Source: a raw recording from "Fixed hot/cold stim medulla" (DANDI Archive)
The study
The authors image live larval zebrafish by two-photon microscopy while the water flowing past them is warmed and cooled, to ask how neurons of the medulla represent hot and cold stimuli.

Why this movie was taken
It is one of many recordings; optical planes through the hindbrain were recorded one after another, each during its own run of the same temperature sequence. It was not chosen for what it shows and may be uneventful. Fish 73, 6 days old, nac -/-; Elavl3-H2B:GCaMP6s; plane index 14, aimed at the medulla, though the field can include neighbouring regions. The indicator sits in neuronal nuclei: each small spot is a nucleus, brighter when its neuron is active. One grey panel, 0-1068 s, 171 frames, each a 6.3 s average, so faster changes are blurred; 0.893 µm pixels. Smoothed, fixed contrast, no motion or bleaching correction; speckle is photon noise and the focal plane can drift. Approximate temperatures: about 24.8 °C to 39 s; 20.6 at 84 s; 24 at 111-141 s; 28.6 at 168-199 s; about 31.5 at 226-313 s; 20.7 at 425 s, drifting to 19.2 by 503 s; 24-25 at 555-630 s; 30-31 at 670-740 s; 26 at 820 s; 24.5 at 877 s; about 20 at 935-975 s; 27 at 1016-1034 s; 26 at 1056 s; 27.6 at the end.

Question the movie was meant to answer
Does nuclear fluorescence in this plane change with water temperature, and if so where, when, and during warming, cooling or steady periods?

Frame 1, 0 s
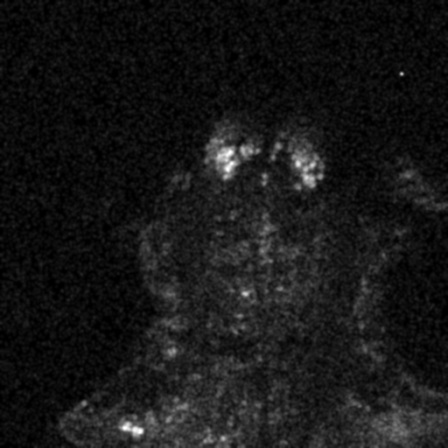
The recording samples neurons in the living brain of a 6-day-old zebrafish, in a plane aimed at the medulla. From other work, skin and trigeminal sensory endings detect water temperature, and their hindbrain targets convert it into signals for warmth, cold or the rate of change, which help guide swimming. Firing lets calcium into a neuron; the calcium reaches the nucleus, where GCaMP6s brightens and then fades over seconds, so each nucleus reports recent activity rather than single spikes. The coming ramps and plateaus can separate neurons that follow temperature itself from those that respond while it changes.

For now the fish is at a steady 24.8 °C, so this is a baseline. Two roughly mirror-image groups of bright nuclei flank the midline, with smaller clusters between them, while nuclei across most of the neighbouring tissue are dim. A few bright nuclei stand out near the midline and at one lateral edge far from the paired groups. The symmetry suggests matching left and right populations, but I cannot name the nucleus from this plane. In other fish of this dataset the medulla tapers toward the side where the paired groups lie here; if this fish was mounted the same way, the groups are caudal. I therefore use "behind" and "rear" only to mean toward the far end of the tissue, away from the groups. Their brightness may mean ongoing activity, strong indicator expression or a favourable depth; only change with temperature can distinguish these.

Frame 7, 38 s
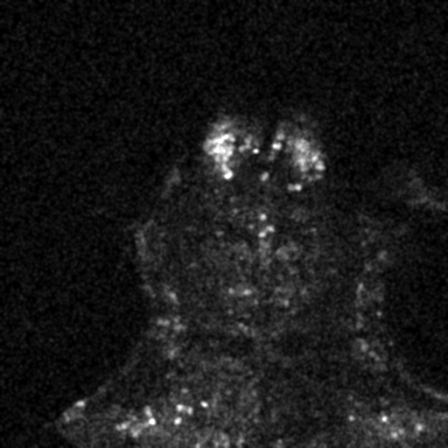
The water has stayed near 24.8 °C, so these changes cannot be a response to the temperature programme. Within about 20 s, three or four midline nuclei behind the paired groups become distinct. Scattered nuclei light up on both sides at the far end of the tissue, and the brightest pair there at the start gives way to neighbours. Most of these newcomers then persist to 38 s instead of fading like a brief calcium transient.

Spontaneous firing could brighten some of these neurons. However, nuclei in separate regions change together while the tissue's outline and the texture of the paired groups also shift, so more likely the focal plane settled and brought different neurons into view. The paired groups remain bright throughout without a clear common rise or fall, which suggests either steady activity or strong expression. The later part of this interval is therefore the safer baseline for the cooling that is about to begin.

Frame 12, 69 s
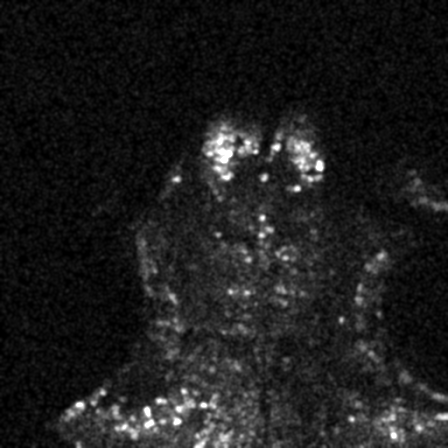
Cooling from about 24.8 toward 20.6 °C coincides with more neurons lighting up, the first candidate cold responses. The clearest recruitment is at the far end of the tissue from the paired groups. On one side, nuclei join the already bright ones from about 44-50 s and accumulate through 69 s, reaching out along the lateral edge; the other side changes less, and at least one nucleus there fades. Nuclei just off the midline also appear or strengthen, and within the paired groups several nuclei brighten, notably at one outer margin.

This gradual build-up fits neurons driven by falling temperature or by cold, with calcium accumulating in their nuclei; a ramp alone cannot separate the two. The midline trio holds its position and stays bright, so a large lateral shift is unlikely. However, skin-like outlines also sharpen, so cooling may have moved the focal plane slightly, and GCaMP itself can change brightness with temperature. Reversal during the coming rewarming would strengthen the neural reading.

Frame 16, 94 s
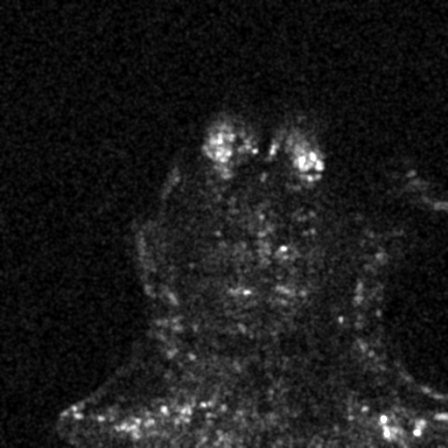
Around the cold turning point recruitment spreads through the hindbrain and then reverses. As the water falls to about 20.6 °C, two successive rows of nuclei light up on both sides of the midline and are brightest at 75-82 s, together with a few single neurons toward each flank of the tissue. The far end peaks at the same moment and by now on both sides. Once rewarming begins, most of these fade together by 94 s, along with the bright nucleus at the tissue margin, the midline trio and much of one paired group. Cold-activated neurons falling silent would do this, with nuclear calcium clearing over seconds.

However, the midline trio was already bright before cooling, and the tissue outline changes along with the neurons, so a focal shift during rewarming probably explains some of the fading. A few nuclei go the other way: several at one far end stay bright or strengthen, another strengthens in the rear row, and the outer margin of one paired group stays bright. One beside the midline outshines its fading neighbour at 94 s, but it had already flared at 57 s during cooling, so intermittent firing fits it better than a warming response. The others could be rewarming responses or neurons newly in focus; a repeat during the next warming would favour activity.

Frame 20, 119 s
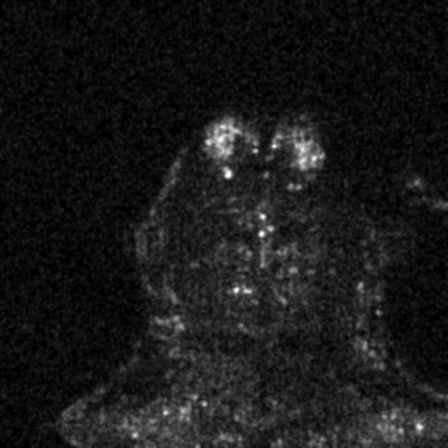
As the water finishes rewarming and steadies near 24 °C, the candidate cold-recruited neurons go on dimming, while a different set brightens. Many nuclei at the far end of the tissue weaken by 119 s, and the bright nuclei at the outer margin of one paired group lose their prominence by about 107 s. Both fit a cold-driven population falling silent.

The nucleus beside the midline that stood out at 94 s is gone by 107 s; since it was also bright during cooling, it probably fires intermittently, while a dimmer neighbour farther back that appears as it disappears also allows a change of depth. A pair of nuclei in the rear row brightens on the plateau, so that pair does not need cold. The midline trio returns, clearest at 119 s, near its baseline temperature; probably the focal plane moved during the cold pulse and partly came back. A compact spot just behind the other paired group strengthens from 107 to 113 s and stays bright on the plateau, making it a candidate for activity that outlasts warming. The tissue outline also changes, so neither explanation is secure.

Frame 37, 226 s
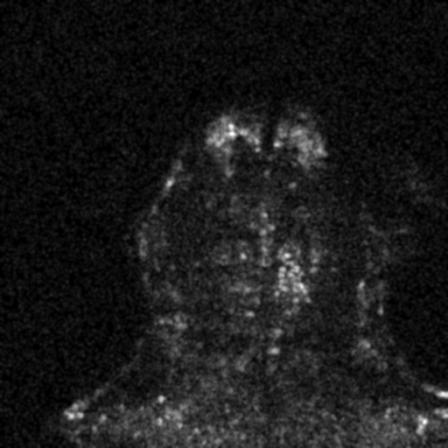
As the water climbs from 28.6 to about 31.5 °C, a dense patch of neurons on one side of the hindbrain midline becomes active together. It is still dim at 220 s and bright at 226 s, so the onset takes no more than one averaged frame; a few nuclei strung out behind it join in, and the opposite side shows little matching rise. A smaller set at the rear edge of the patch lit earlier, at 176-182 s with the step to 28.6 °C, faded by about 195 s, and returned at 207-220 s on this ramp. Those few probably respond to warming, while the dense patch joins only at the top of the ramp. A far-end cluster also fired near 188 s, and one of its nuclei stayed bright. Not every burst needs heat: at 138 s, just before warming, far-end nuclei on both sides flashed together for one frame.

The midline trio and the spot behind one paired group dim as the patch lights up, and the tissue outline changes, so the plane also moved. A tilt alone is unlikely, because in three neighbouring planes of this fish, recorded on separate runs, the same ramp brought the same side to a peak at 220-232 s. Probably heat crossed a threshold or triggered a lateralised motor bout; in other larval work, hindbrain populations with one-sided responses accompany left or right turning (PMC3674334). No tail record is available to decide.

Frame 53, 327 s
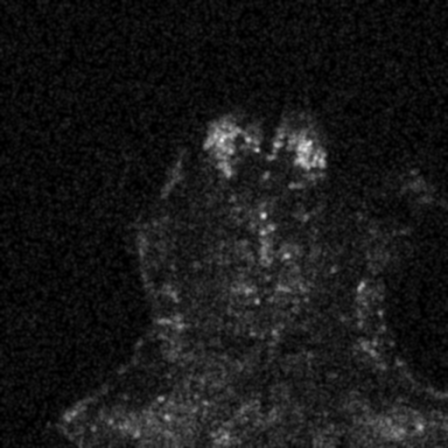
The one-sided hindbrain patch falls silent almost at once, then fires again as the heat ends. Most of the first burst is gone by 232 s, yet the plateau near 31.5 °C lasts until about 313 s, so these neurons do not encode sustained heat. At 314 s, as cooling starts, the patch lights up again almost as strongly, with some neurons across the midline and at the far end joining in; only a few rear nuclei are still bright at 320 s. Firing at the top of warming and again at the onset of cooling argues against a pure heating signal. It better suits a turn or struggle, perhaps provoked by a change in temperature. The tissue outline shifts in the same frame, as movement would cause, so a brief tilt may add to the burst.

For the rest of the plateau, most medullary neurons show no sustained heat response. One nucleus within the patch fires repeatedly between about 245 and 300 s. At the far end, a nucleus near the lateral margin brightens from the heating ramp to about 258 s and has largely faded by 300 s, a candidate heat response that adapts. A second, in the inner cluster, stays bright from 182 to about 245 s and then flickers, but it also fired during the first cooling, so it is not specific to heat. The outer part of one paired group brightens gradually from before cooling starts, and slow focal drift may contribute. At 327 s a nucleus at the patch's front edge remains bright, probably left over from the burst.

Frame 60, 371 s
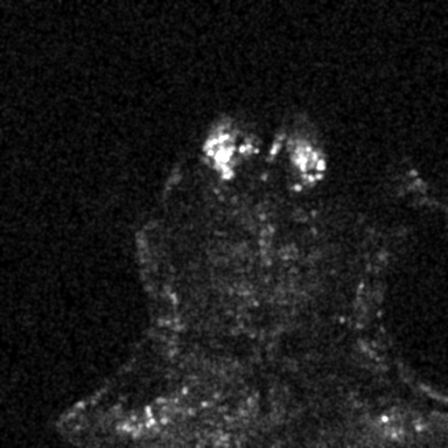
Cooling now drives the clearest candidate response so far: both paired groups brighten together. Individual nuclei begin to stand out around 339-352 s and keep gaining through 371 s, mostly toward the rear and outer parts of each group. At the far end, nuclei on both sides follow from about 358 s, with a fuller cluster on one side. The first cooling also recruited the far end and an outer paired-group margin, and this repeat strengthens the cold reading.

On a roughly even ramp the water would still be above the 24.8 °C baseline when the rise began, so these neurons probably respond to falling temperature rather than absolute cold. The slow climb would reflect sustained firing, with calcium accumulating in the nuclei.

The intervening hindbrain does not brighten, arguing against a uniform temperature effect on GCaMP. However, the midline trio dims and nuclei sharpen, so focal shift may contribute. The spot behind one paired group also intensifies, weakening its earlier reading as activity outlasting warming. The isolated nucleus seen at 327 s soon fades, consistent with a brief event.

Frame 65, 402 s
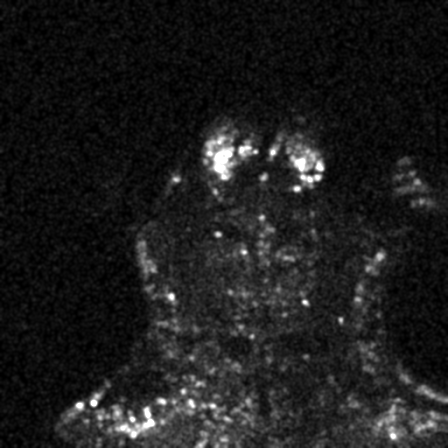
As cooling continues, by an even-ramp estimate from about 26 to 23 °C, recruitment spreads from the populations already active to scattered single hindbrain neurons. One lateral nucleus emerges at 383 s and is bright by 390 s, one nearer the midline follows by 396 s, and one farther back on the opposite side is prominent at 402 s. The first two persist, so they look more like sustained firing than isolated flashes. Their staggered onsets suggest different thresholds around or below the baseline temperature, making them candidate cold-level neurons.

The paired groups hold their brightness with little further gain, perhaps near a plateau, although the brightest nuclei may exceed the display range. At the far end, one side gains more bright nuclei; on the other, the leading nucleus fades while neighbours appear.

That exchange, the bright spots emerging along the skin and the newly banded lateral tissue point to further focal movement. It could reveal single nuclei too, so their fate during rewarming matters.

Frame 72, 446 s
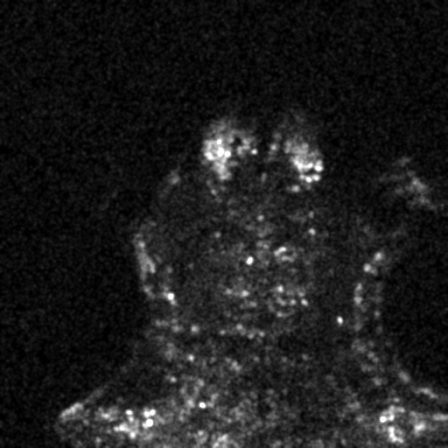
As fast cooling gives way to a slow drift below about 20.7 °C, the paired groups begin to relax, supporting a response to falling temperature with adaptation. Their brightest cores thin out after about 427 s, especially on one side, though the rear, outer nuclei of the other group stay bright.

Meanwhile, two small clusters of hindbrain neurons, one behind the other, become prominent from about 415 s on one side of the midline, with a weaker match across it. They lie where the two rows lit at the first cold turning point, so late recruitment as the water becomes cool has now repeated, perhaps in repeating segmental populations. A few single neurons nearer the flanks also reach full brightness between about 400 and 415 s and hold it. Other single neurons turn over: the lateral one stays bright through 433 s, then is almost gone by 446 s; the one nearer the midline fades as a slightly more posterior neighbour lights up at 433-440 s. Since the water remains cold, my reading of these two as cold-level neurons weakens, while the steady flank neurons become better candidates.

The midline spot between the groups and bright spots along the tissue outline also fade, while the far end shifts brightness between sides, so a drifting or tilting plane may explain part of this exchange.

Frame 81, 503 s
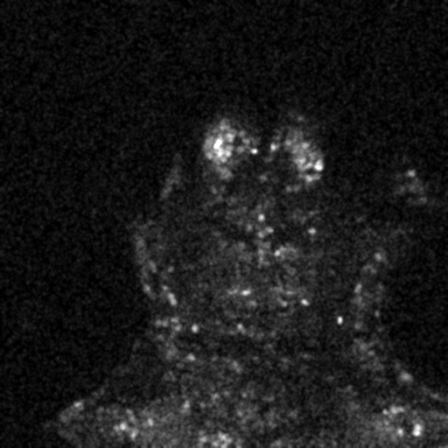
Cold-recruited neurons now separate into two kinds as the water drifts to its coldest yet, about 19.2 °C. Most keep quieting: a typical one has lost about two thirds of its gain by the end of the drift, which argues that many respond to the fall itself and adapt rather than report absolute cold. The rear, outer nuclei of the longer-lasting paired group lose much of their brightness by 503 s, though both groups remain bright. The two hindbrain clusters thin out without returning to baseline, and at the far end one side dims progressively while a few nuclei on the other stay bright. The single neuron near the midline is gone by 465 s, another episode lasting tens of seconds in steady cold.

A minority do not adapt. At least three single neurons nearer the flanks, two on one side and one on the other, bright since about 400 s, keep nearly all their signal through 503 s. They are the best candidates so far for reporting cold itself.

A midline column of nuclei also re-emerges from about 477 s and persists, probably including the earlier trio. These neurons could recover as rapid cooling ends, but their return alongside a changing tissue outline suggests that the plane is drifting back, so some of the dimming may be focal rather than adaptation.

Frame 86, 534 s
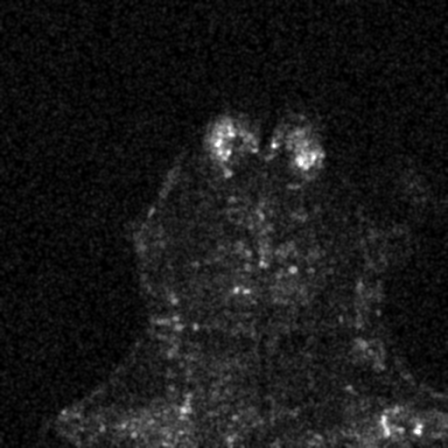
Rewarming, by an even-ramp estimate from 19.2 to about 22 °C, quiets scattered hindbrain neurons but does not silence the paired groups. The front midline nuclei, the lone lateral nucleus and one far-end cluster lose prominence gradually, mainly between 509 and 534 s. Losing cold drive could explain this, but spots and patches along the skin fade too and its outline extends elsewhere, so the plane has probably moved, as it seemed to during the first rewarming. The midline column's earlier return therefore looks less like neural recovery.

Both paired groups stay bright, although in one the peak moves from its outer rim toward its core. Their activity or expression is thus not set simply by how cold the water is.

A few neurons brighten instead: a second nucleus joins a bright neighbour beside the midline by 528 s, another across the midline becomes distinct at 534 s, and the inner edge of the other far-end cluster strengthens from about 521 s. These are candidate warming responses, but newly focused nuclei would look similar.

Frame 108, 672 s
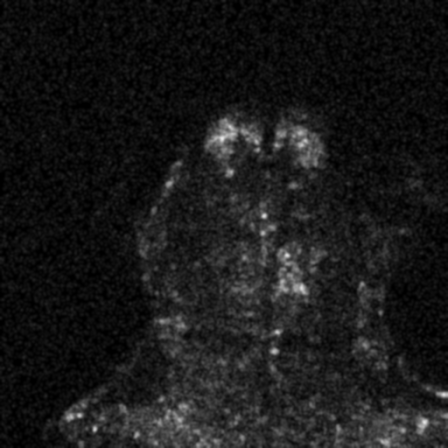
Strong heating again activates a dense one-sided patch of hindbrain neurons, largely the same population as at 226 s. A few nuclei at its rear edge light first, from about 660 s, as they did on both earlier warming steps, so these few are repeated candidates for a warming response. The dense patch follows only at 672 s, as the water reaches 30-31 °C, with two nuclei lit near the midline behind it. Heating is a plausible trigger, but the patch also fired at 314 s as cooling began. In runs at other depths of this fish, this hindbrain region burst in steady water near 24.8 °C too, and three such runs show no clear burst at this second heating. A heat-evoked or spontaneous turn or struggle therefore fits better than a fixed heat code. The midline trio stays recognisable, though dimmer, so tilt alone is unlikely to produce the patch.

Earlier, at 553 s as rewarming ends, far-end nuclei on both sides and scattered hindbrain neurons flash together for a single frame, another brief burst without strong heat. On the 24-25 °C plateau, the candidate warming neurons of 534 s have faded and the brightest far-end cells lose prominence. They may have responded only during warming, but the trio sharpens simultaneously, so refocusing is equally plausible. Both paired groups stay bright until about 628 s, then dim during heating, consistent with reduced cold-related drive or focal shift.

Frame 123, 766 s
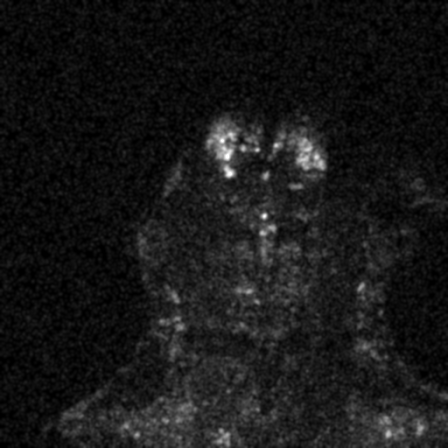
The hindbrain burst ends as quickly as the others: the one-sided patch and the two nuclei behind it are quiet by 678 s, although the water stays at 30-31 °C until about 740 s. The midline trio stays sharp afterwards, so the patch is transient rather than a code for sustained heat; a motor bout remains the simplest reading. One far-end cluster is prominent from about 685 to 722 s, then fades. Its nuclei include those that fired near 188 s on the first hot step, so it may be a repeated, adapting response to warmth, though its brightest member also fired in the first cooling. Across the midline, the rear-row pair lights at 723-735 s in hot water and weakens by 754 s, as it did near 24 °C earlier, so these neurons are not tied to one temperature.

Both paired groups then brighten at their rear and outer parts, most clearly by 766 s. This resembles the previous cooling, but the water may hardly have cooled: runs of the same programme in this fish still read about 30-31 °C at 764 s. The spot behind one group and a midline nucleus between them also strengthen from about 716-735 s. Release from heat suppression or slow focal drift may therefore start the rise before falling temperature adds to it.

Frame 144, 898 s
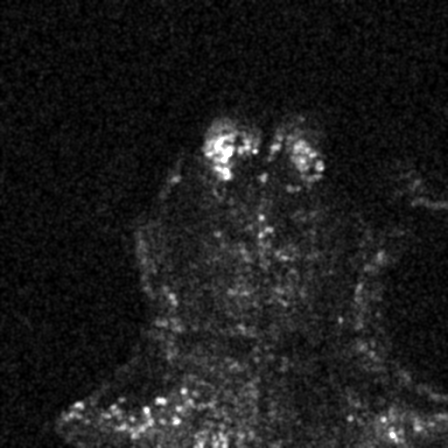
Faster cooling again recruits neurons at the far end of the tissue. One far-end cluster brightens at 810 s, while the water is still falling toward 26 °C, and quiets by 829-854 s as cooling slows to under half its earlier average rate. A few nuclei return by 880 s, and by 898 s, at roughly 23 °C, many are bright from the lateral edge inward; the other side has gained much less so far. Together with the two earlier coolings, this favours sensitivity to falling temperature, although a cold threshold could contribute to the latest rise.

A lone lateral neuron follows the same schedule: bright at 804-829 s, almost lost by 854 s when cooling is slow, and back by 880 s as it quickens. The same neuron lit during both earlier coolings and faded in the long cold, so it is one of the clearest single candidates for a falling-temperature response.

The paired groups stay bright throughout; one dips slightly during the slow stretch and gains again by 898 s, probably from renewed cooling drive. In the adjacent plane, recorded on another run, one group shows the same dip and return, which supports real activity. The midline trio remains recognisable, so the plane is fairly stable, but the tissue outline also brightens at 898 s, leaving tilt as a possible contributor to the one-sided surge.

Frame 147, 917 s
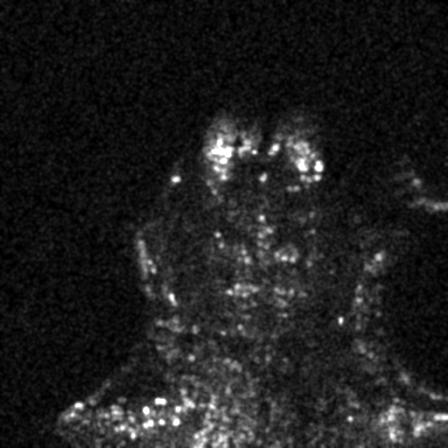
The cooling ramp now recruits small clusters of hindbrain neurons on both sides of the midline, arranged as two successive rows behind the trio. Their nuclei are faint at 898 s and strengthen steadily to 917 s, as the water falls from roughly 23 to 21.4 °C on an even ramp. The layout and estimated temperature resemble the rows seen at 75-82 s and again from about 415 s, so they are probably the same population, recruited late in all three coolings. The repeat favours neurons that need a cool level; since many faded only partly in the earlier steady cold, both falling temperature and cold itself may drive them. Single flank neurons near the rear of the medulla light over the same interval, as in the earlier coolings.

In one paired group, the rear outer nuclei intensify from 905 s, while the other group's brightness redistributes. The far-end cluster recruited by 898 s stays bright, and the opposite far end now follows, reaching half its gain about 12 s later, so the response is bilateral but staggered. The trio holds its position, but spots along the tissue outline sharpen too, so a small focal shift may exaggerate the new rows. Those spots rise and fall with the neurons in every cooling, however, and some may be ganglion neurons rather than skin.

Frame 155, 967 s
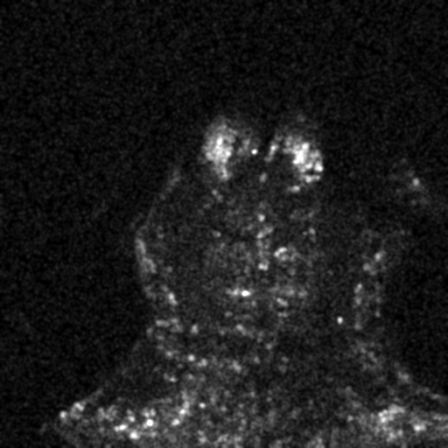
Many cooling-recruited neurons quiet as the fall stops and the water holds near 20 °C, repeating the decline seen in the previous cold period, but a minority again stay on. The prominent far-end cluster is still bright at 924 s, then loses nuclei progressively, giving up about two fifths of its gain by 967 s. One paired group loses its brightest cores by about 936 s, while the rear outer nuclei of the other weaken more slowly. This favours drive from falling temperature followed by adaptation, with nuclear calcium clearing gradually.

The single flank neurons hold most of their brightness through 967 s, as they did through the previous long cold, which strengthens the case that some neurons here report cold itself. The hindbrain rows fade unevenly: the front row nearly disappears on one side but keeps a small cluster on the other, while one nucleus in the rear row strengthens from about 942 s. Its position also lit near 24 °C and in hot water at 729 s, so it is a poor candidate for a cold signal.

The midline trio holds its position but dims late, and spots along the tissue outline fade too, so focal drift may contribute. One paired group again brightens toward its core, as at 534 s, but now without rewarming, so that shift is probably partly focal.

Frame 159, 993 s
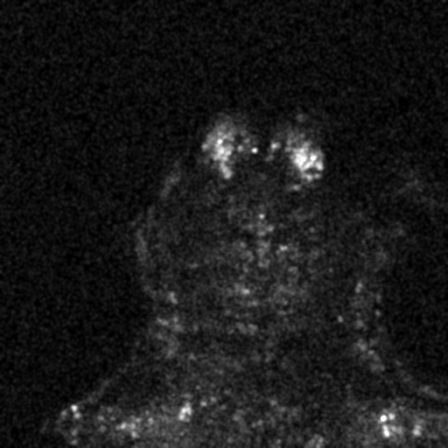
Rewarming from about 20 to 23 °C (even-ramp estimate) quiets the last hindbrain neurons active in the cold. The single flank neurons that held through the cold, including the lone lateral nucleus, lose most of their signal between about 974 and 993 s, and the small front-row cluster fades over the same period. Loss of cold drive, with nuclear calcium clearing over seconds, fits this timing; together with the previous cold period it is good evidence that these few neurons follow cold itself. The rear-row nucleus also weakens at 980 s and is faint by 993 s, but its earlier firing near 24 °C and in hot water makes it less specific.

However, the midline trio and tissue outlines also fade, as in both earlier rewarmings, so a warming-linked focal shift probably contributes.

The paired groups stay bright, with some redistribution among their nuclei, so warming this far does not silence them. At the far end, many nuclei on one side dim, but a compact inner group persists, and a few nuclei across the midline stand out from 986 s. These could be warming responses, but refocusing could also reveal them.

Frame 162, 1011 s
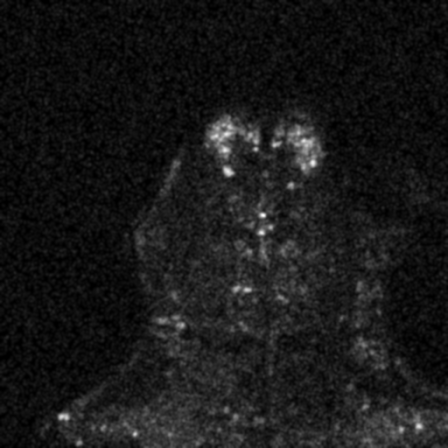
Warming from about 23 to 26 °C (even-ramp estimate) now quiets the neurons that had stayed bright at the far end of the tissue. The compact inner group loses prominence by 999 s, and most of the cluster across the midline fades between 999 and 1011 s. Because warming continues, that cluster does not signal warming in general. At least one of its nuclei was also bright at the same stage of the first rewarming, at 94-107 s, so a brief response to leaving the cold is possible, as is the same depth passing through focus.

One paired group loses its bright rear, outer core in steps, as expected if cold-related drive is withdrawn, while the inner arms of both groups become more distinct. The midline trio sharpens, a pair of nuclei farther back emerges by 1005 s, and compact spots stand out behind both groups. Nuclei in such different places changing together with the tissue outline point mainly to the plane returning toward its earlier depth, as in the first rewarming, so the groups' redistribution is probably partly focal.

The one-sided hindbrain patch remains silent, so warming as such does not reliably trigger it.

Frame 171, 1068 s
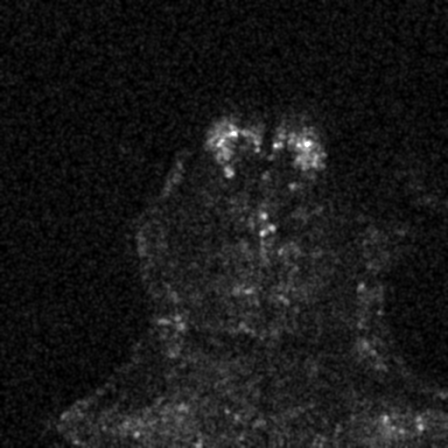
Mild warmth near 26-27.6 °C brings only a small, brief response, and it comes with the dip rather than the warmth. Both paired groups brighten by roughly a fifth from about 1024 s to a peak near 1049 s, as the water slips from 27 to 26 °C, and sink back by 1068 s once warming resumes. A few far-end nuclei on one side light at about 1049-1061 s and then fade, one of them a nucleus that also fired in earlier coolings. One group rose and fell similarly in the adjacent plane on another run, so this resembles the larger cooling responses in miniature. The trio is also brightest near 1049 s and the rise starts before the dip, so focal drift probably contributes. The last rear, outer bright nucleus of one group fades by 1018 s, as expected if strong cold-related drive is withdrawn.

The one-sided hindbrain patch stays silent. Since it fired at the end of two heat ramps but also at the start of a cooling, its silence here does not by itself show that it needs stronger heat.

Overall, repeated cooling gives the strongest case for temperature-related activity, in the far end, the paired groups and the midline-flanking rows, with a few flank neurons tracking cold itself. The dense bursts are real but more likely tied to movement than to a heat level, and sustained heat coding remains unproven.

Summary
In larval zebrafish, skin and trigeminal endings sense water temperature, and hindbrain circuits turn it into signals for behaviour. Here, nuclear calcium shows three patterns. First, all three coolings recruit neurons. The paired groups rise early, both far ends follow, and two midline-flanking rows join last, once the water is cool (75-82 s, from about 400-415 s, and by 917 s). Most then fade while the water stays cold, which suggests adaptation, but a few single flank neurons hold until rewarming. Second, a few nuclei at the rear edge of a hindbrain patch brighten on the three warming steps that reach 28.6 °C or more. Third, the dense patch itself bursts, mainly on one side, at 226, 314 and 672 s, each burst largely over within one or two 6.3 s frames.

The plane does move with temperature: cold frames look more like the next plane in the series than hot frames do. Yet runs at other depths of this fish show cooling responses with the same timing, so the shift cannot explain them all. The groups are probably caudal, judging from other fish; "behind" meant away from them.

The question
Yes, for cooling. Far ends, paired groups and hindbrain rows brighten in all three coolings, and most dim during steady cold, favouring falling temperature over absolute cold. One lateral neuron even dims when cooling slows (854 s) and returns when it quickens (880 s). At least three flank neurons stay bright through both long cold periods (about 400-503 s and 911-967 s) and fade on rewarming, so a minority probably follow cold itself. Warming evidence is weaker: the rear-edge nuclei at 176-182, 207-220 and 660-672 s, and one far-end nucleus that rises with heat and fades on the plateau. Sustained heat coding is unproven. The dense bursts coincide with two heat-ramp ends but also with a cooling onset. Without motion correction or tail recording, cause is not settled.

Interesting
1. The patch fires mainly on the same side three times. At the first strong heating, three other planes of this fish also peak on that side at 220-232 s, but at other times this region bursts in mild or cooling water, sometimes on both sides. I am fairly confident that it is neural and favour turns or struggles over a heat circuit. Tail recording during repeated heating, including in paralysed fish, would separate sensory from motor drive.

2. Cold drive seems to split into many adapting neurons and a few sustained ones, with late-joining rows between. Confidence is moderate for adaptation, since other planes share it, and lower for the sustained cells, which are few. Cooling by equal steps from different starting temperatures, with long holds and volumetric imaging, would test rate against level.

3. The far-end response is bilateral, but one side leads by about 7-19 s and gains somewhat more. At two more distant planes the lead is small or absent, so a tilted plane or depth-dependent neurons are likelier than true asymmetry. A calcium-independent nuclear marker for registration, across many fish, would decide. It would also show whether the bright tissue outline, which follows cooling in every plane checked, is skin moving into focus or cold-sensitive ganglion neurons.

